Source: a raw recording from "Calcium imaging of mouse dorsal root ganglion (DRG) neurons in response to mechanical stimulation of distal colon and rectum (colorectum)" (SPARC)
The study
The authors keep mouse DRGs (T12 to S1) connected to the colorectum ex vivo, in 32–34°C Krebs solution, and image neurons during mechanical (distension, mucosal shear) and chemical stimulation of the gut, to characterise colorectal afferents and map their locations.

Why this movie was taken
It is one of many recordings across animals, ganglia and stimuli, not chosen for its content. It shows the T13 DRG of a 16.7-week female (saline group). The stimulus, read from the file name, is mucosal shear, fluid flow along the colorectal lining (20–30 ml/min in the record); onset times are not recorded. VGLUT2 sensory neurons express GCaMP6f (brighter when calcium rises); widefield. Only a small share of a ganglion's neurons serve the colon. Top: fluorescence as deposited, reduced in size. Bottom: same field, aligned, each spot's rise over baseline relative to its surroundings (black none, white 4%), lightly smoothed; it hides field-wide changes, and focus shifts, movement or debris can light it up. Rings or crescents during shifts are probably dust. 175 frames, 0–34.8 s, one kept in 12, so brief events may be missed. Scale unrecorded; the record's pixel size and frame rate do not fit this file.

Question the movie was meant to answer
Do any neurons in this ganglion change calcium during mucosal shear, and if so which, when and where?

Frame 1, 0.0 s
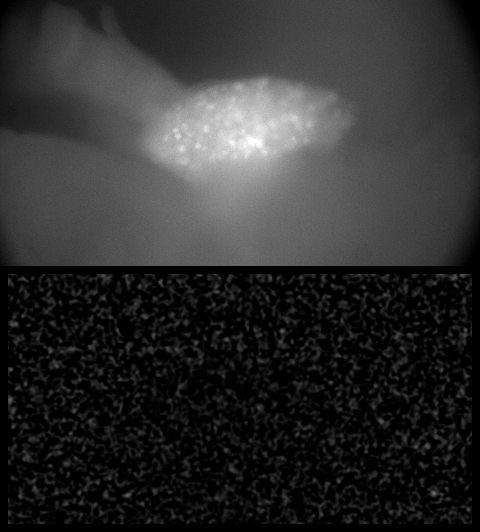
The T13 dorsal root ganglion holds the cell bodies of spinal sensory neurons, each sending one branch out to a peripheral target and the other into the spinal cord. Here it is the bright spindle of tissue, packed with round somata and continuous at one end with a paler trunk, probably root or nerve. Most of these neurons serve skin, muscle or other viscera; only a few should reach the colorectum. When fluid shears the mucosa, a sensitive ending would depolarise, probably by opening mechanically gated channels, and fire spikes that travel to the ganglion. As spikes invade the soma, voltage-gated calcium channels open and GCaMP6f brightens within a fraction of a second, then fades more slowly as calcium is pumped out or buffered. The experiment asks whether any T13 soma does this.

For now the ganglion looks quiet. Some somata glow more than others, but resting brightness reflects GCaMP6f expression, depth and focus as well as calcium, so it does not mark active cells. The rise-over-baseline map shows only weak speckle, no stronger over the ganglion than over the surrounding tissue, so no neuron stands out. Whether shear has begun is unknown, so this is a starting point rather than a proven pre-stimulus rest.

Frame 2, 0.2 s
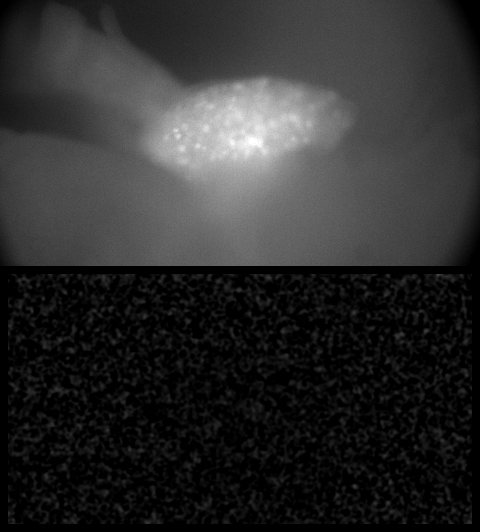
The ganglion stays quiet over this fifth of a second: no soma shows a calcium rise that separates it from its neighbours. The same cell bodies glow at about the same brightness, and the faint speckle in the rise-over-baseline map weakens everywhere, including where there is no ganglion, so it reflects noise rather than neurons falling silent together.

GCaMP6f is fast enough that a burst of spikes reaching a soma in this interval should have begun to brighten it. In lumbosacral ganglia imaged this way even a single spike usually raises somatic fluorescence by more than 3% [PMC6513768], so one or two spikes would go unseen mainly in deep or blurred cells, where out-of-focus light from the packed neurons around and beneath dilutes the change. The fair reading is therefore no detectable somatic response yet, which fits either shear that has not started or a ganglion with few colonic afferents in view.

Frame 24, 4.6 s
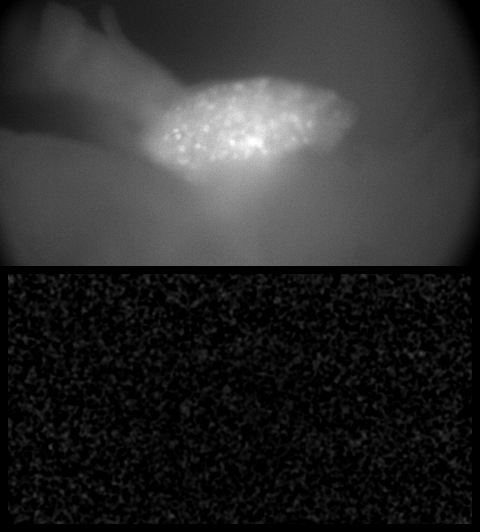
The ganglion shows no spike-like calcium signal through 4.6 s: no soma rises and then decays, and the rise-over-baseline speckle is at least as strong over the surrounding tissue as over the neurons. The brightest cell bodies also keep their relative brightness.

One soma-sized spot does change. At the edge of a cluster of cell bodies in the half of the ganglion away from the trunk, the fluorescence starts about 2% low, recovers at about 3.6 to 4.0 s and then holds level. A neuron that had fired would fade again as calcium was pumped out, so this is more likely a speck that had been shading the cells and moved off than a cell switching on.

Otherwise the longer window makes the silence more informative. In somata imaged this way a GCaMP6f rise takes 1 to 2 s to return to baseline [PMC6513768], so firing by an in-focus neuron should span several frames even in this thinned record. Deep or out-of-focus cells could still be missed. The lack of spontaneous flashes also fits what is known of uninjured DRG neurons, most of which fire little unless their endings are stimulated. With the shear onset unknown, this cannot yet be called a failure to respond.

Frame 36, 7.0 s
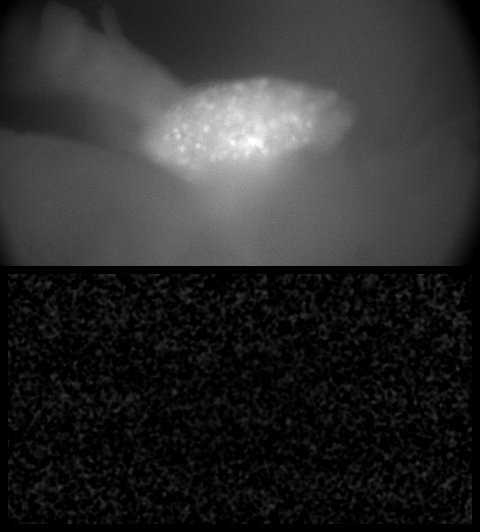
The ganglion stays quiet to 7.0 s: no soma holds a calcium rise from one moment to the next, and the brightest cell bodies keep their relative brightness. The faint rise-over-baseline speckle reshuffles constantly and is no stronger over the neurons than over tissue without somata, so it is noise rather than firing.

What this adds is mainly time. If shear is already flowing, no in-focus neuron is answering with a discharge strong enough to load its soma with calcium. Known colonic afferents differ: mucosal ones give a brief burst to light stroking, while others need stretch or probing [PMC6288476]. A brief burst should still leave somatic calcium raised for a second or so, long enough to show in several kept frames, so missing one between frames is unlikely for a cell in focus. Equally, flow may not have begun, or the few colonic neurons here may lie deep. The frames cannot separate these possibilities.

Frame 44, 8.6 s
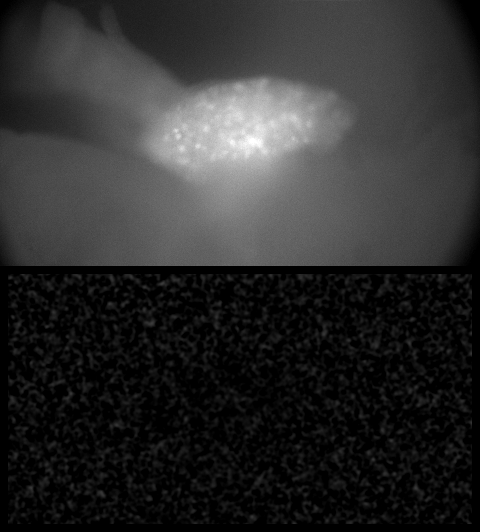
The ganglion's neurons show no detectable calcium response through 8.6 s: no soma brightens and stays bright from one moment to the next, and the faint rise-over-baseline speckle reshuffles over neurons and bare tissue alike. The cell bodies also hold their places and relative brightness, so a response is not being hidden by an obvious shift or loss of focus.

This extends the quiet stretch without explaining it. Either no in-focus neuron is receiving spikes from its ending, or the cells that fire lie too deep or too blurred for their small rise to emerge from the noise. Spikes could also pass from the peripheral branch to the spinal branch with little invasion of the soma, since the cell body sits on a side stem; models of unmyelinated DRG neurons show that hyperpolarisation can block entry into the soma [PMC4686302], though nothing here tests that.

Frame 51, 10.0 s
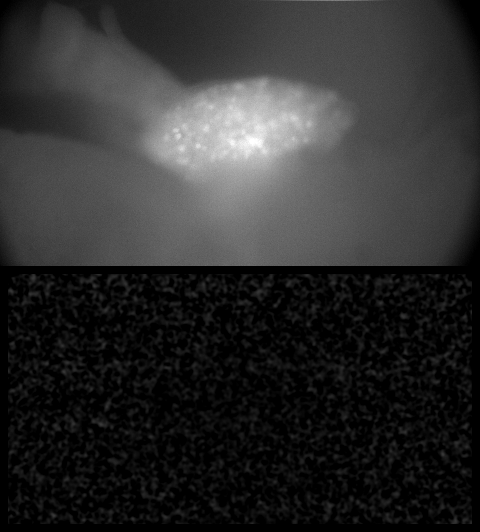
The ganglion's neurons remain without a detectable calcium response through 10.0 s. No soma brightens and holds its rise, and the brightest cell bodies keep their places and relative brightness. The faint rise-over-baseline speckle changes from moment to moment and lies over tissue without somata as much as over the neurons, so it gives no sign of firing.

Ten seconds of silence argues against any in-focus neuron carrying strong ongoing discharge, but it does not show that these cells are insensitive to shear, because flow may still not have begun. If it has, the few colonic afferents likely to be here may be out of focus or tuned to stretch or probing rather than surface flow. A response that starts later and stays fixed to one cell body would be the clearest evidence of a shear-sensitive neuron.

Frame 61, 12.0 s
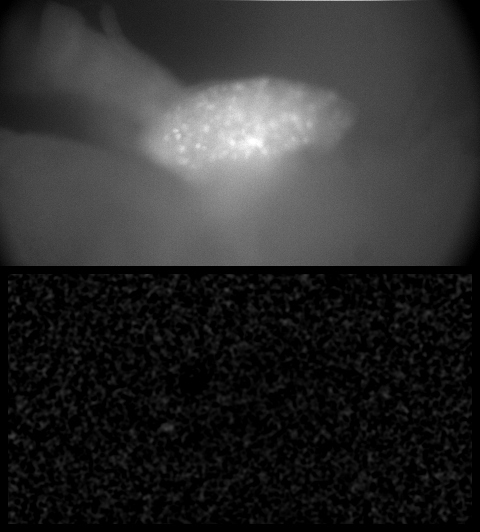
The ganglion's neurons still show no established calcium response, but at 12.0 s one candidate appears. A small patch at the ganglion's lower margin, toward the end that joins the trunk, rises slightly above the surrounding speckle. It was absent at 11.6 s and first discernible at 11.8 s, and the fluorescence itself is up by about 1.6% there, too little to pick out by eye. If a neuron there had just received spikes from its ending, calcium entry would begin this way, and GCaMP6f should keep that same spot bright over the next few frames. The ganglion has not shifted measurably, so tissue movement across this bright edge is an unlikely cause, but so small a rise could still be chance.

From about 10.8 s a patch some 1% dimmer than before also forms over the upper part of the ganglion near the trunk and drifts slowly downward. Neurons cannot move like this, so it is probably something out of focus passing over and dimming the cells, not falling calcium. It could hide a weak response beneath it.

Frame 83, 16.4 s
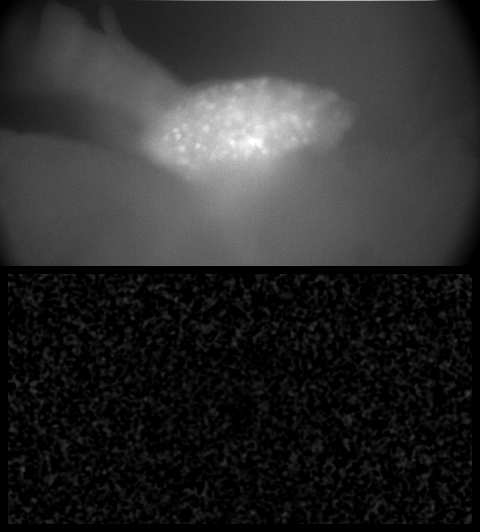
One neuron, or two adjacent ones, at the ganglion's lower margin near the trunk probably had a calcium transient. The patch first seen around 12.0 s stays in the same place, and its fluorescence climbs over more than a second to about 2.5% above rest near 13.0 s, falls to about half by 13.6 s, lingers near 1% until about 15.6 s and has almost gone by 16.4 s. One spike would peak almost at once, so the slow climb suggests a train of spikes whose calcium summed, followed by pumping and buffering. The lingering tail, longer than the 1 to 2 s usual in these somata [PMC6513768], would fit a few later spikes.

The evidence is moderate. The rise appears in the fluorescence itself, so it is not merely dimming of its surroundings, and the ganglion did not move. The drifting shadow travels steadily while the patch stays fixed, which argues against both being one object, but it dims the neighbourhood from about 13.6 s and makes the tail less certain. The patch is also longer than one neighbouring soma and matches no distinct cell body, as an out-of-focus cell might. Even if neural, the transient cannot be assigned to shear without an onset time; spontaneous firing would look the same. No other neuron shows a convincing rise.

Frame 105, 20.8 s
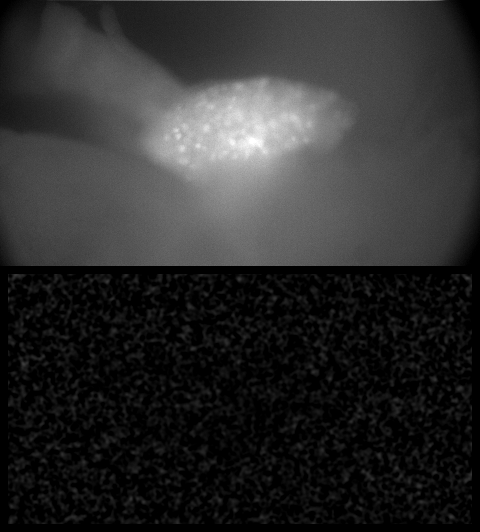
The ganglion's neurons are quiet again from 16.4 to 20.8 s. The last trace of the rise at the lower margin near the trunk is gone by about 17 s, and that spot does not light up again; no other soma holds a calcium rise. The drifting shadow is no longer evident and the cell bodies keep their places and focus, so this silence is easier to trust than the seconds just after that event.

The lack of a repeat limits what the earlier signal can mean. It does not look like the start of sustained or regular bursting. If real, it could be an adapting afferent that fired as flow began or changed and then fell silent while flow continued; mucosal afferents are generally silent at rest and answer light stroking with a brief burst [PMC6288476]. It could also be one spontaneous burst or, less likely, an artefact of the passing shadow. Without the shear onset, these frames cannot choose between them.

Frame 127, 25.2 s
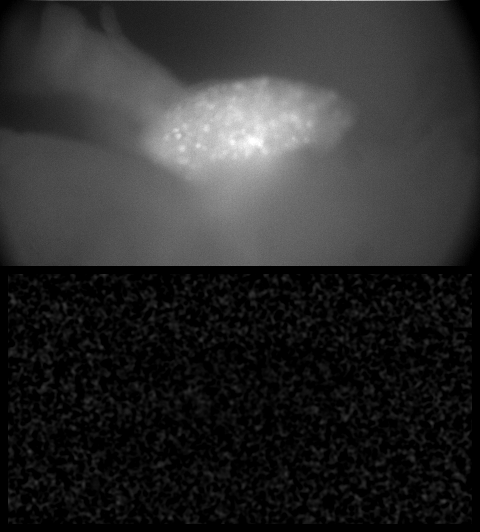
The ganglion's neurons stay quiet from 20.8 to 25.2 s. No soma shows a calcium transient of its own, and the spot at the lower margin near the trunk that probably gave a transient around 13 s remains silent. From about 23.5 s the whole ganglion settles by a tiny amount, and its upper margin brightens by 1 to 2% along most of its length. Neurons do not fire as a continuous rim, so this is movement or focus rather than calcium, and it shows what an edge artefact looks like here: a line, unlike the compact spot seen earlier.

This silence carries some weight, because the rise-over-baseline speckle is fainter over the ganglion than over the dimmer tissue around it, as expected where more light makes photon noise proportionally smaller. A lasting local rise like the earlier one should therefore have stood out. Several seconds without a repeat makes sustained firing by an in-focus neuron unlikely, whether driven by flow or spontaneous. An adapting afferent that had already answered would look like this, but so would a ganglion with no shear-sensitive neuron in focus, or shear that has not begun.

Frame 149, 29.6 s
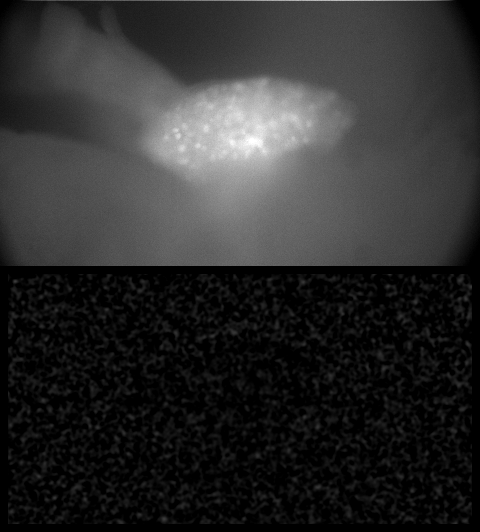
The ganglion's neurons remain quiet from 25.2 to 29.6 s. No soma develops a rise of its own, the rise-over-baseline speckle keeps reshuffling and remains weaker over the ganglion than around it, and the spot at the lower margin near the trunk that probably gave a transient around 13 s stays silent. The slight displacement that began near 23.5 s partly reverses after about 28.5 s. The upper margin dims again and the smallest somata soften a little by 29.6 s, both better explained by tissue settling and focus than by falling calcium.

The spot has now gone more than 12 s without a visible repeat. If that transient was neural, it was an isolated burst rather than part of a regular rhythm or a discharge maintained by flow. Nor is there any sign of a delayed response, such as cells recruited as shear continues or firing when flow stops, although neither the start nor the end of flow is known. Activity in deeper colonic neurons would still go unseen.

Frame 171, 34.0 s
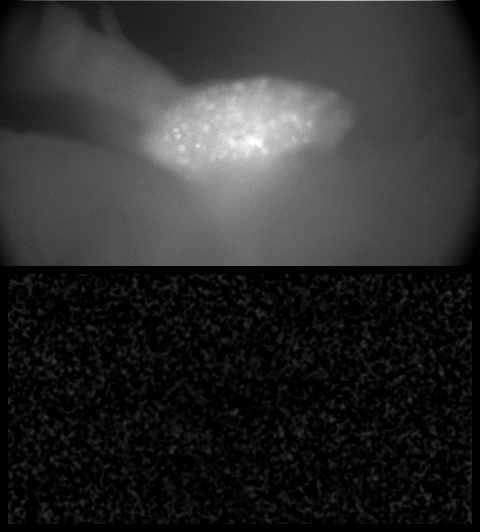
The ganglion's neurons stay quiet from 29.6 to 34.0 s. No soma holds a calcium rise, and the spot at the lower margin near the trunk, where a transient probably occurred around 13 s, does not light up again. The cell bodies keep their places and the small somata near the trunk keep about the same contrast, so no response is being hidden by a change of focus.

With the recording almost over, the answer to its question is a cautious one: a single small, unrepeated rise is the only candidate. No in-focus neuron shows the strong, lasting calcium load expected of sustained firing. That would fit a T13 ganglion, whose colonic afferents run in the splanchnic nerves. Many endings on that route are mesenteric or serosal, which need probing or strong stretch and ignore stroking; mucosal ones exist there too [PMC6288476]. Deep cells, or flow outside this window, would look the same. Silence here therefore does not prove insensitivity to shear.

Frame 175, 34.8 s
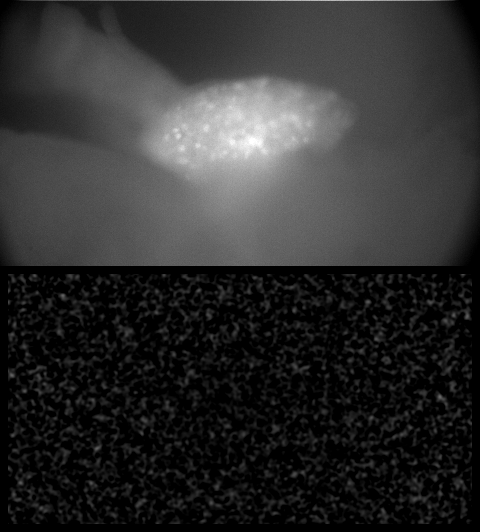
The ganglion's neurons end the recording as quiet as they began it, with no detectable calcium response. From 34.0 to 34.8 s no soma brightens and holds a rise, and the lower-margin spot near the trunk that probably gave a transient around 13 s stays silent. At 34.8 s the rise-over-baseline speckle strengthens all at once, but it is strongest over tissue without somata and remains weaker over the ganglion. It is therefore noise rather than neurons firing together, and probably comes from less averaging at the end of the record, which would also explain the similar speckle at 0.0 s.

Across the movie, then, one small, unrepeated rise is the only candidate for afferent activity, and no in-focus neuron shows sustained firing. That rise is more likely a neuron than an artefact, since it held its place, appeared in the fluorescence and came without tissue movement. Whether it was a response to shear or a spontaneous burst cannot be settled without the flow onset, ideally with repeated stimuli that bring back the same soma's response.

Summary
The T13 ganglion holds the somata of spinal sensory neurons, only a few of which should serve the colorectum. Shear at the mucosa would open probable mechanically gated channels in a sensitive ending. Spikes reaching the soma would then admit calcium and brighten GCaMP6f. For the first 11.6 s no soma showed a spike-like rise; one soma-sized spot recovered from a 2% dimming near 3.8 s and stayed level, probably because something shading it moved off. From about 10.8 s a shadow, probably out of focus, drifted down from the upper ganglion near the trunk. From about 11.8 s a local rise grew at the lower margin near the trunk. It reached about 2.5% near 13.0 s, had halved by 13.6 s, lingered near 1% until about 15.6 s and was gone by about 17 s. Its fixed position, slow climb and decay fit a train of spikes. No convincing rise followed up to 34.8 s: the upper margin brightened as a line from about 23.5 s when the tissue shifted slightly, which is not calcium. The neurons were therefore largely silent at the sensitivity of this recording.

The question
The movie answers only in part. The one candidate is a neuron, or two adjacent ones, at the lower margin near the trunk, active from about 11.8 to 16 s. The 12.0 s frame shows it as a faint patch, absent at 0.0 and 7.0 s and again at 25.2 and 34.8 s. The rise is measurable in the fluorescence itself, though too small to see by eye, and no tissue movement accompanies it. Without the flow onset, even a real transient cannot be tied to shear. Nor does the silence elsewhere prove insensitivity: colonic neurons may be out of focus or need stretch or probing. A brief burst in a focused soma should not slip between frames, because GCaMP6f there takes 1 to 2 s to recover [PMC6513768].

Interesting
1. The candidate transient did not repeat. In a companion recording of the same field, probably during distension, two other somata gave clear rises, one reaching about 4%, while this spot stayed silent. So the ganglion has responsive neurons this imaging can detect, and the pattern would suit a mucosal afferent, a class that answers shear but not distension [PMC6513768]. One trial cannot exclude a spontaneous burst, and the nearby shadow leaves some doubt. Confidence that it is neural is moderate, and that it is shear-driven low. The full-rate recording, repeated timed shear and a calcium-insensitive reference dye would separate these.

2. Somata differ greatly in resting brightness, and several small, sharply bright ones sit near the trunk. They could express more GCaMP6f, lie nearer the focal plane, or hold high calcium because of stress. The pattern is clear, its cause unknown. Zero-calcium solution followed by ionomycin, with optical sectioning and a viability dye, would test this.

3. Apart from the candidate, no neuron flashed over 34.8 s. This suggests low ongoing excitability, as expected of uninjured neurons, though deep cells or failed invasion of the soma would look the same. Confidence is moderate for cells in focus. Nerve stimulation with simultaneous soma imaging would set the detection limit, and high potassium at the end would confirm that the cells can respond.

